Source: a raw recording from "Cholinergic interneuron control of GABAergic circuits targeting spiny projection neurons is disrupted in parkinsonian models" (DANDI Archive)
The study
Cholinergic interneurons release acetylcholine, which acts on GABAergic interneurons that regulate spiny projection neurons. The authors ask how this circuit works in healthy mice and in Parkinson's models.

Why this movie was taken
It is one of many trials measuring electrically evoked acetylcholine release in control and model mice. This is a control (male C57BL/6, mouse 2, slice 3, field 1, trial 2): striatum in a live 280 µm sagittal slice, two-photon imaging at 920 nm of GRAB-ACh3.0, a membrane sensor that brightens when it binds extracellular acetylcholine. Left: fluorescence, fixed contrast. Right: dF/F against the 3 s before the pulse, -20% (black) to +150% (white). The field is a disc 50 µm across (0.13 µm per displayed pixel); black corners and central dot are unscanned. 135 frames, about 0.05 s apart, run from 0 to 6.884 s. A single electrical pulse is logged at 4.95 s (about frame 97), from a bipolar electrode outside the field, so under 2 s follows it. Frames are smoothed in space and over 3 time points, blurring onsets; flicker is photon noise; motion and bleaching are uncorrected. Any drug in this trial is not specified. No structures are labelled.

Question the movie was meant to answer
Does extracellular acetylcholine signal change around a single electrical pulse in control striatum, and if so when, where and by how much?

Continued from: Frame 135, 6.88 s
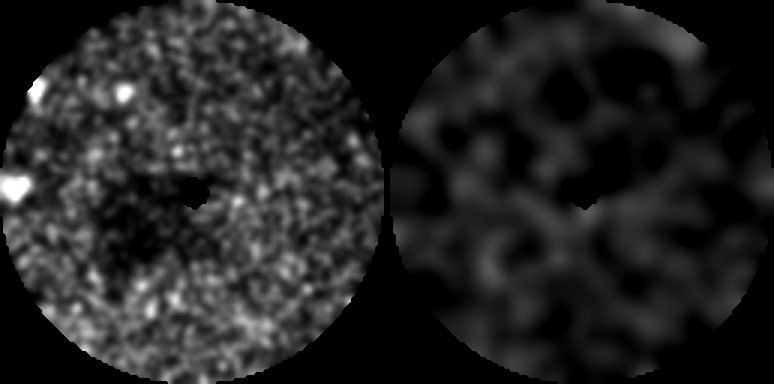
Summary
In striatum, cholinergic interneuron axons release acetylcholine into the neuropil, acetylcholinesterase and diffusion clear it, and GRAB-ACh3.0 on expressing membranes brightens while it is bound. A pulse that recruits many of these axons should therefore lift the sensor across most of the field, and here it does.

From 0 to 4.83 s the neuropil stayed unstimulated: weak dF/F patches came and went as noise would. The mean sensor signal began 5 to 8% above the pre-pulse reference, fell over the first second and then declined slowly, as other control recordings also do, so bleaching or sensor settling is likelier than falling acetylcholine.

At the pulse the sensor rose together across the neuropil. It was about 8% above its preceding level at 4.93 s, where time averaging mixes in frames after the pulse, and peaked at about 14% at 4.98 to 5.03 s. It fell to about 7% by 5.14 s and 4% by 5.19 s, and reached baseline by about 5.5 s. No second rise followed through 6.88 s.

The dark, sensor-poor area kept its extent throughout, and the bright deposits moved by no more than about 0.2 µm, too little to cause the rise.

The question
The movie answers this for one field and one trial. Extracellular acetylcholine signal does change around the pulse. When: it begins within about 50 to 100 ms of the logged 4.95 s, peaks within about 0.1 s, loses half its height roughly 0.1 s later and is over by about 0.5 s. Where: nearly everywhere in the neuropil, in all four quarters, with stronger patches such as the neuropil between a bright deposit and the field centre, and little gain in the dark area. By how much: about 14% above the level just before the pulse, or near 13% dF/F against the 3 s reference, in field-averaged sensor fluorescence. The frames from 4.93 to 5.19 s carry the evidence, and the rise is over ten times the frame-to-frame scatter.

The response is small beside other controls. Two recordings from other slices of this mouse peaked near 26% and 43%, and two from other mice near 66% and 78%, all with the same onset. The movie cannot say whether fewer axons were recruited, less was released per axon, or expression or an unspecified drug limited the signal. Sensor brightness is not a concentration, and time averaging lowers and blurs the peak.

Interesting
1. The evoked signal is brief. Half is lost in about 0.1 s, which implies fast clearance and sensor unbinding. In other striatal slices an acetylcholinesterase inhibitor prolongs single-pulse signals without clearly raising their peak (PMC13449880). I am confident of the fast fall, less so of how enzyme, diffusion and sensor share it. Adding an inhibitor to this field, with faster unaveraged scanning, would test this.

2. The rise is field-wide but uneven, with some patches gaining about twice the mean. This could mark clusters of release sites, uneven sensor membrane, or noise in one trial. I am sure of the shared rise, moderately sure that it varies from place to place, and unsure of individual hot spots. Averaging repeated trials and labelling cholinergic axons would decide.

3. No comparable spontaneous transient appears in the 4.9 s before the pulse, although cholinergic interneurons fire at about 3 to 10 Hz in slices (PMC8878708). Their firing is probably unsynchronised, so single events stay below the noise. I am fairly sure no event as large as the evoked one occurred. Cell-attached recording of an interneuron during imaging would show what one spike contributes.

